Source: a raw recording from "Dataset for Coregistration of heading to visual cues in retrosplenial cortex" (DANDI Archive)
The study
The authors image calcium activity in the retrosplenial cortex of awake, head-fixed mice in an air-floated circular chamber with visual cues on its wall. A motor turns the chamber and the mouse walks along with the floor, so its heading relative to the cues changes while its head stays still. They ask how this region aligns the sense of heading with visual landmarks.

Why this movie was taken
It is one of many sessions, here with identical cues on opposite walls; it was not chosen for what it shows. Male mouse SKKS100 (Slc17a7-Cre, TITL-GCaMP6s): excitatory cell bodies and neuropil express GCaMP6s, brighter when a neuron fires. One two-photon fluorescence panel (920 nm), 1.82 µm pixels, about 690 µm across. Excerpt of 53.7 s, 180 frames 0.3 s apart, each averaging 3 raw frames; 2x2 binned, lightly smoothed, fixed contrast, no motion or bleaching correction. Fast changes are blurred. Chamber still 0.0-3.8 s, then turning at about 20 degrees/s from 3.9 s to the end; back at the starting heading at 22.0 and 40.0 s. Lighting is not recorded; the picture may be rotated or mirrored.

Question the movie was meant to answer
Does the activity of individual neurons vary with heading when the chamber's cues are duplicated, and if so how?

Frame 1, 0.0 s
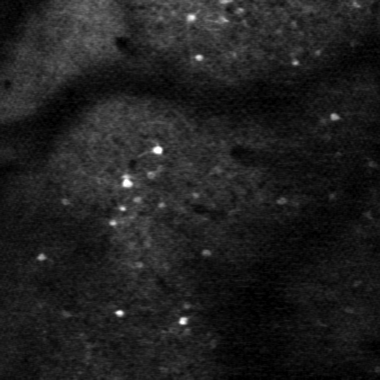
Excitatory neurons of the retrosplenial cortex sit here in a mesh of axons and dendrites, the neuropil, which gives the diffuse glow. The broad dark bands crossing the tissue are probably shadows of overlying surface vessels, and the small dark holes vessels passing through the plane. When a neuron fires, calcium enters through voltage-gated channels and binds GCaMP6s, which brightens within a few hundred milliseconds and fades over a second or more, so each cell reports a smoothed trace of its spiking.

From other work, this region receives head-direction signals from the anterior thalamus and visual input from visual cortex. Identical cues on opposite walls set these against each other: a cell driven by the view alone should respond twice per turn, about every 9 s, whereas a cell following an internal sense of heading should respond once, about every 18 s.

The chamber is still, so the mouse holds one heading. Only a couple of dozen cell bodies stand out, a few strongly, including one with a dendrite-like process extending from its soma. Most neurons are probably near baseline and lost in the neuropil. The bright ones may be firing or may simply hold more indicator; one frame cannot separate these, nor show heading tuning.

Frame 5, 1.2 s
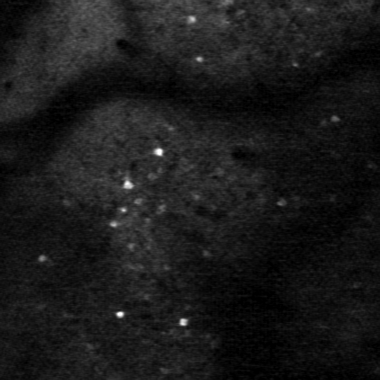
While the mouse holds its heading, several neurons dim together over about a second, and the neuropil darkens with them. The cell beyond the vessel shadow and the isolated one on the far flank lose much of their signal, and the process leaving the brightest soma fades almost completely. This gradual fall fits calcium being pumped out and unbinding from GCaMP6s after firing that ended before or near the start of the recording. However, the whole tissue also shifts by about 3 µm, and a small tilt in depth would likewise lose a thin process and bring other structures into focus, such as the faint body that emerges near the brightest soma.

Of the two bright cells far from that cluster, one holds steady and is either still firing or rich in indicator, though near-saturated display could hide a modest fall. The other has begun to dim, as expected if its firing has stopped. Since heading has not changed, none of this can be heading tuning; it is a sample of the drift that any tuning must exceed.

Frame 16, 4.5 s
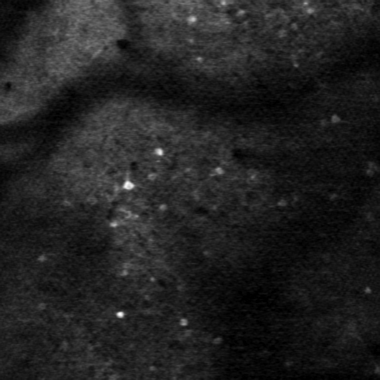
About half a second after the chamber starts turning, activity rises sharply across the tissue. By 4.5 s the neuropil is brighter on both sides of the vessel shadow, a few somata beside the central cluster stand out, and the triangular neuron regains its signal along with the process leaving its soma. Calcium entering soma and dendrite together would explain that. A slower climb had already begun about two seconds before the turn, so rotation did not start all of it. The head is fixed, so the likely drives are walking, arousal and, if the lights are on, optic flow, rather than vestibular input. The tissue moves sideways by well under a micrometre at onset, which argues against a large shift but does not exclude one in depth.

Not everything follows the turn. Some neurons beyond the shadow, the regrouped spots below the triangular neuron and a cell on the far flank emerged while the chamber was still. One of the two bright cells far from the central cluster keeps fading from the start, as calcium would after firing stopped; its partner stays bright. Heading has changed only about 12 degrees, too little to show tuning.

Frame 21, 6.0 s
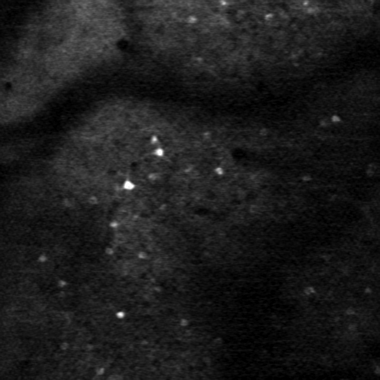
The tissue-wide rise fades while the turn continues: the neuropil is brightest around 4.5-4.8 s and has dimmed by 6.0 s. It therefore looks like a transient response around movement onset, perhaps arousal, rather than drive sustained by optic flow or walking.

Individual neurons now diverge from this background. A neuron beside the bright central cell switches on between 4.5 and 5.1 s and stays bright as the neuropil falls, which fits spike-driven calcium entry. A second neuron, between the central cell and the vessel hole, comes on at the same moment and also stays lit. The triangular neuron climbs to display saturation and stays there, and the central cell recovers, while a cell beyond the vessel shadow dims.

Several fainter somata appear around 5.1-5.4 s, some below the triangular neuron. Vessel holes also become rounder or emerge then, so a depth shift could explain part of this.

Heading has changed about 42 degrees. The newly active neighbour of the central cell is a candidate for tuning: a return near 14 s would favour the repeated view, and one only near 23 s a single heading.

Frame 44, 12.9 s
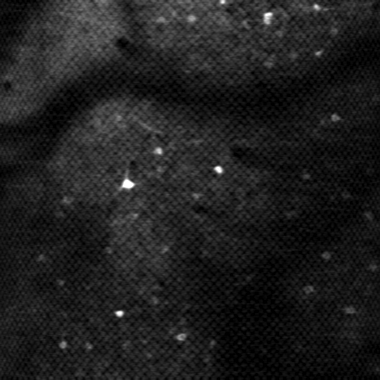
Different neurons carry the activity as the mouse turns from about 42 to 180 degrees. The candidate beside the central cell loses about half its signal in two seconds and is nearly gone by 10-11 s, a gradual loss that fits tapering firing followed by calcium clearance. The central cell then dims too. The neuron between it and the vessel hole, lit since the turn began, sags near 9 s and then climbs from about 10 s to near saturation by 12.6 s. Beyond the vessel shadow, another neuron climbs over the same seconds. The triangular neuron stays saturated, so any modulation there is hidden.

The isolated bright cell on the far flank sinks steadily to about 10.8 s and recovers by 12.0 s. At 180 degrees the duplicated cues should recreate the starting view, so this could be twice-per-turn tuning, but one trough proves little.

A depth shift probably contributes: processes appear near the central cell and on the triangular soma, one vessel hole changes shape, and faint somata swap in and out. The fading candidate's next test is still near 14 s.

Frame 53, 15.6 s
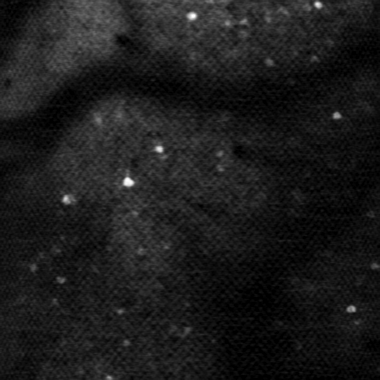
A second burst recruits neurons across the field as the mouse turns from about 180 to 234 degrees. Between 13.2 and 13.8 s about ten cells brighten together, among them the flank neuron on the far side of the triangular cell, a neuron at the vessel hole closer to the vessel shadow than the one already active, and cells on the far flank and beyond the shadow. The neuropil rises with them by about a quarter, though no new turn began, so a shared drive such as arousal or a change in gait is more likely than heading alone. The flank neuron peaks near 14.4 s, with a thin process beside it showing briefly, as if calcium entered soma and dendrite together.

The earlier neuron at the hole loses most of its signal by 14.7 s, before the tissue moves, which fits calcium clearance. Call it the outer vessel-hole neuron and its newly lit partner the inner one.

From 15.3 s the tissue shifts by 3-4 µm and more than a dozen cells drop at once, including the inner and flank neurons, while one beyond the shadow stays bright. Those losses are probably focus. At its 14 s test the earlier candidate stays dark, which weakens twice-per-turn tuning.

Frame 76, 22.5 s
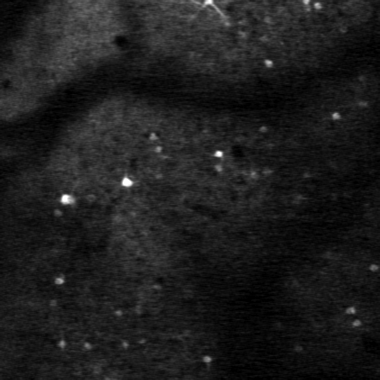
The inner vessel-hole neuron, not the outer one, carries the strong signal at the vessel hole as the mouse completes its first full turn. It had come on near 13.5 s and is bright again from 18.6 s, while the outer neuron, which was near saturation at 12.6 s, shows only a brief rise near 20.4 s. Two cells taking turns therefore give no evidence of one cell firing twice per turn.

The tissue moves repeatedly here, by up to 7 µm near 17.7 s, and many cells dim and recover with each excursion. The inner neuron's troughs near 15.6-18.0 and 21.3 s fall on these movements, as do dips in the triangular and isolated flank neurons, so they are probably changes in depth.

Slower changes outlast the movements. The flank neuron climbs to saturation by 18.0 s and stays there, so its earlier peak was not a narrow heading field. Beyond the vessel shadow one neuron fades while another fills with signal along its radiating dendrites, which suggests strong firing, though focus may help expose it.

The central cell gradually fades as the early candidate returns beside it, peaking near 21.6 s. That is about 16 s after its first peak, closer to once per turn than twice, though early.

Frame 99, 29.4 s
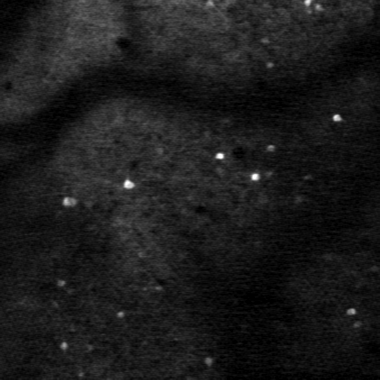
Activity moves to neurons beyond the vessel hole as the mouse turns from about 10 to 148 degrees of its second lap. One there is faint until 22.2 s, brightens steadily from about 22.8 s and reaches saturation by 28 s, while a fainter neighbour emerges by 24 s and later fades. The flank neuron declines from about 26 s, as expected if its firing slows and calcium is cleared, so these opposite trends are not field-wide.

The inner vessel-hole neuron stays bright for more than half a turn, too long for a narrow heading field. The outer one stays faint at the headings where it was near saturation on the first lap, which argues against once-per-turn tuning in that cell. A dip at 27.0 s shared by the inner, triangular and isolated flank neurons coincides with a shift of about 3 µm, so it is probably depth.

The early candidate fades by about 24 s. Its two active periods overlap only near the starting heading, so a broad once-per-turn preference remains possible.

By 29.4 s the neuron with radiating dendrites has lost most of its signal; the tissue shifts by a few micrometres, so focus may contribute. The newly active neuron can be tested near 33 and 42 s.

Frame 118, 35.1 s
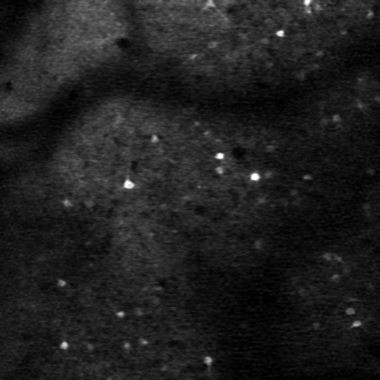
Activity builds in new neurons as the mouse turns from about 148 to 262 degrees, while the strongest neuron beyond the vessel hole simply stays on. It remains saturated through its 33 s test, with no quiet phase since it lit near 23 s, so it follows neither one heading nor the repeated view narrowly. The isolated cell farther out on that flank instead fades gradually from about 30 s, and the flank neuron past the triangular cell stays low, both as calcium clearance would look.

Beyond the vessel shadow, another neuron begins to rise near 30 s, is bright by 32.4 s and stays bright, which suggests sustained firing. The outer vessel-hole neuron strengthens modestly from 31 s. On the first lap it was fading at these headings, so it is not repeating a heading response.

The early candidate, between the vessel shadow and the triangular neuron, comes back at 33.3-33.6 s and brightens to 35.1 s. It starts about 140 degrees before the heading of its first onset, so its timing is loose.

The tissue stays within about a micrometre from 30 s, so these slow rises are more likely calcium than movement, although the reappearing dendrites and faint somata leave some room for a small depth change.

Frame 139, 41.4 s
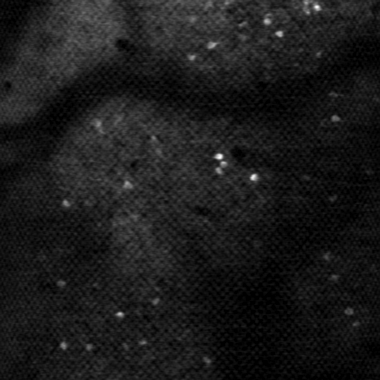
The early candidate fires again near the starting heading as the mouse turns from about 262 degrees to 28 degrees of the third lap. It brightens to a peak near 39.3 s, so its peaks on three successive passes fall within about 40 degrees of one another, around the start. That makes it the best once-per-turn candidate here, although it now stays lit over a much wider range.

A different cell, squeezed between the inner and outer vessel-hole neurons, rises from about 38.5 s, peaks near 40.2 s and is still clear at 41.4 s. The outer neuron also brightens at 40.2 s, while the inner one holds steady, so some of the drive may be shared.

The triangular neuron fades from about 37 s, probably because its firing slows and calcium clears. Beyond the vessel shadow, several neurons brighten from 37 to 40 s as the radiating dendrites fade. The strong neuron beyond the vessel hole dims slightly but is still bright near its 42 s test.

Between 40.5 and 41.4 s many cells and the neuropil dim together, the tissue shifts by about 3 µm, and the candidate gives way to a process-like strand. A depth shift therefore probably contributes, and crosshatched noise obscures the faintest cells.

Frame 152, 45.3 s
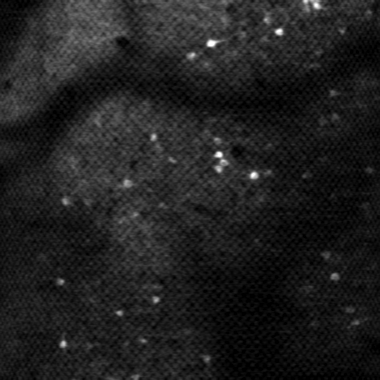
Activity sags and then recovers, partly in a shared step, as the mouse turns from about 28 to 106 degrees of its third lap. The strong neuron beyond the vessel hole falls by more than a third to 44.4 s, at headings where it was climbing on the second lap, which argues against once-per-turn tuning. Between 45.0 and 45.3 s it jumps back within one frame, together with several other cells around the vessel hole and the neuropil. A common burst of drive or a sudden change in focus would fit that better than separate heading responses.

Selective changes also occur. Beyond the vessel shadow, one neuron, active since before 40 s, dips at 43.2 s and then climbs to near saturation by 45.3 s with a process lit beside its soma. That suggests a burst of spiking with calcium entering soma and dendrite together, since its rise begins before the shared step.

The early candidate resolves again from a strand into a compact soma by 42.9 s, as the tissue shifts by about 2 µm, so focus may help expose it. It is still lit at 106 degrees, a wider range than on its second pass. The squeezed cell at the vessel hole also stays lit, across more than 100 degrees.

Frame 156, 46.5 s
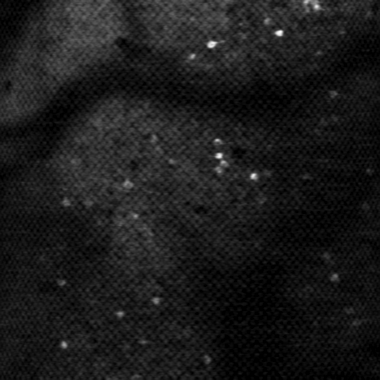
Activity ebbs across much of the imaged tissue as the mouse turns from about 106 to 130 degrees. The early candidate, between the vessel shadow and the triangular neuron, loses more than half of its signal in steady steps from 45.3 to 46.5 s, several somata on both far flanks dim, and the neuropil darkens by about a sixth. Calcium clearance after firing slows would fit this pace. A shared fall in drive is possible, but the tissue also shifts by about 2 µm, so a small depth change could explain part of it.

The loss is uneven. Beyond the shadow, the neuron that climbed before 45.3 s dims only slightly and keeps its process lit, so it is probably still firing or clearing a large calcium load. At the vessel hole, the cell nearest the shadow brightens modestly as the one farthest from it, the outer neuron, fades. That divergence suggests separate firing, though tilt could contribute. This 24-degree turn is too short to test tuning.

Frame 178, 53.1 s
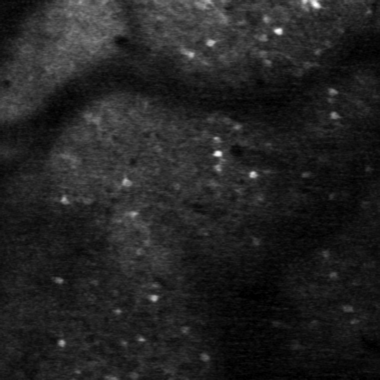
Neighbouring neurons at the vessel hole go separate ways before a broad rise at the end, as the mouse turns from about 130 to 262 degrees of its third lap. The squeezed cell fades by about 48.6 s while the one farthest from the shadow brightens by 47.7 s and stays bright to about 51.9 s. The cell nearest the shadow also strengthens to about 49 s. The tissue stays within about a micrometre meanwhile, so these cells probably fire separately. Beyond the shadow, the saturated neuron declines from about 47 s and loses its process by the end, consistent with calcium clearance.

Between 52.5 and 53.1 s the neuropil brightens, two somata stand out on the flank past the vessel hole and strands appear beyond the shadow. Arousal or a change in gait could drive this, but the tissue shifts by about 5 µm, so new focal structures probably contribute.

The early candidate fades to near baseline by 52 s, before that shift. It was lit at these headings on the second lap but dark on the first, so its active range is not stable. It was weak or dark near the opposite heading on all three laps, though, so a broad preference near the start remains possible. Fewer than three laps leave no convincingly heading-tuned neuron.

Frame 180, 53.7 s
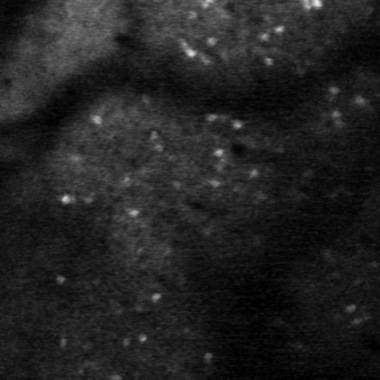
The tissue has probably moved in depth, exposing a different set of neurons, more than the circuit has changed its firing. Between 53.4 and 53.7 s the two brightest cells around the vessel hole and the triangular neuron all lose much of their signal within one frame, faster than GCaMP6s usually releases calcium. Over the same interval a small vessel hole near the triangular neuron vanishes, several somata sharpen near the vessel shadow and on the far flank, and the tissue shifts sideways by about 4 µm. A step or change in gait could cause this brain movement.

Real firing may be mixed in: the flank neuron and a soma with its process beyond the shadow have brightened since about 53 s, but focus could do the same.

The early candidate, between the shadow and the triangular neuron, reappears faintly as a compact body. Because this happens as the plane moves, its return cannot be read as firing. The 12-degree turn adds no test of heading tuning, which would need motion correction and more laps.

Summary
Excitatory retrosplenial neurons fire sparsely here, and spike-driven calcium entry brightens GCaMP6s in their somata and sometimes their processes. From other work, the region receives head-direction signals from the anterior thalamus (PMC10932540) and visual input. With the chamber still (0.0-3.8 s), several neurons and the neuropil first dimmed, then the neuropil crept up. At turn onset it jumped to a peak at 4.5-4.8 s and fell by 6.0 s while turning continued. A second burst at 13.2-13.8 s recruited about ten cells together, with no new turn. Between and after these bursts, activity passed among small sets of neurons: the early candidate beside the central cell (from 4.8 s), the outer vessel-hole neuron (4.8-14.5 s), the inner one (from 13.5 s to near the end), the flank neuron (13.5 s until it faded from about 26 s), the neuron beyond the hole (from 22.8 s) and a cell beyond the shadow (near saturation by 45.3 s). The triangular neuron stayed bright until about 37 s. From 15 to 30 s the tissue moved repeatedly by several micrometres and about a third of the brighter cells dimmed or brightened with it, so many brief dips there are movement. It was steadiest from 30 to 40 s, when the slow changes are the best evidence for firing.

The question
Not answered for heading tuning. Individual neurons change activity while heading changes, but across 93 bright cell bodies, aligned for sideways movement, first- and second-lap activity was no more alike at matched headings (median correlation -0.25) than at shifted ones, and none stood out at one or two cycles per turn. Simulated tuned cells passed the lap comparison easily (above 0.9). The alternating inner and outer vessel-hole neurons could be mistaken for one cell firing twice per turn. The neuron beyond the hole stayed on for about a full turn, then faded at headings where it had risen before. The early candidate is the one weak lead for once per turn. Fewer than three laps, slow drifts, depth shifts and saturation leave weak tuning possible. Traces corrected for depth, many laps in both directions and single-cue sessions are needed.

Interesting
1. The early candidate peaked near the starting heading on three passes (about 5.3, 21.7 and 39.3 s) and was weak or dark near the opposite heading each time. In rats, retrosplenial cells in twofold-symmetric spaces can be bidirectional (PMC9761682); this cell is not. Confidence is low: it is one of many cells, its active range widened to over half a turn on the last pass, and its first peak coincided with turn onset. More laps, starting from different headings, would test it.

2. Neighbours at the vessel hole fired separately: the outer neuron faded as the inner one came on (13.5-14.7 s), and from 46.5 to 51.9 s the squeezed cell faded while the outer one brightened with the tissue nearly still. Adjacent excitatory cells may receive different inputs. Confidence is moderate. Volumetric imaging with pairwise correlations against distance would test it.

3. Brief field-wide bursts occurred at turn onset and again at 13.2-13.8 s, perhaps arousal or gait changes. A second session of the same field showed an even larger rise at turn onset (about 40 percent), but one other session under the same mouse's name and three from other mice showed 10 percent or less. Confidence that it is neural is low to moderate, since movement may contribute. Pupil and running records, repeated starts in light and darkness, and a calcium-insensitive second label would separate these.

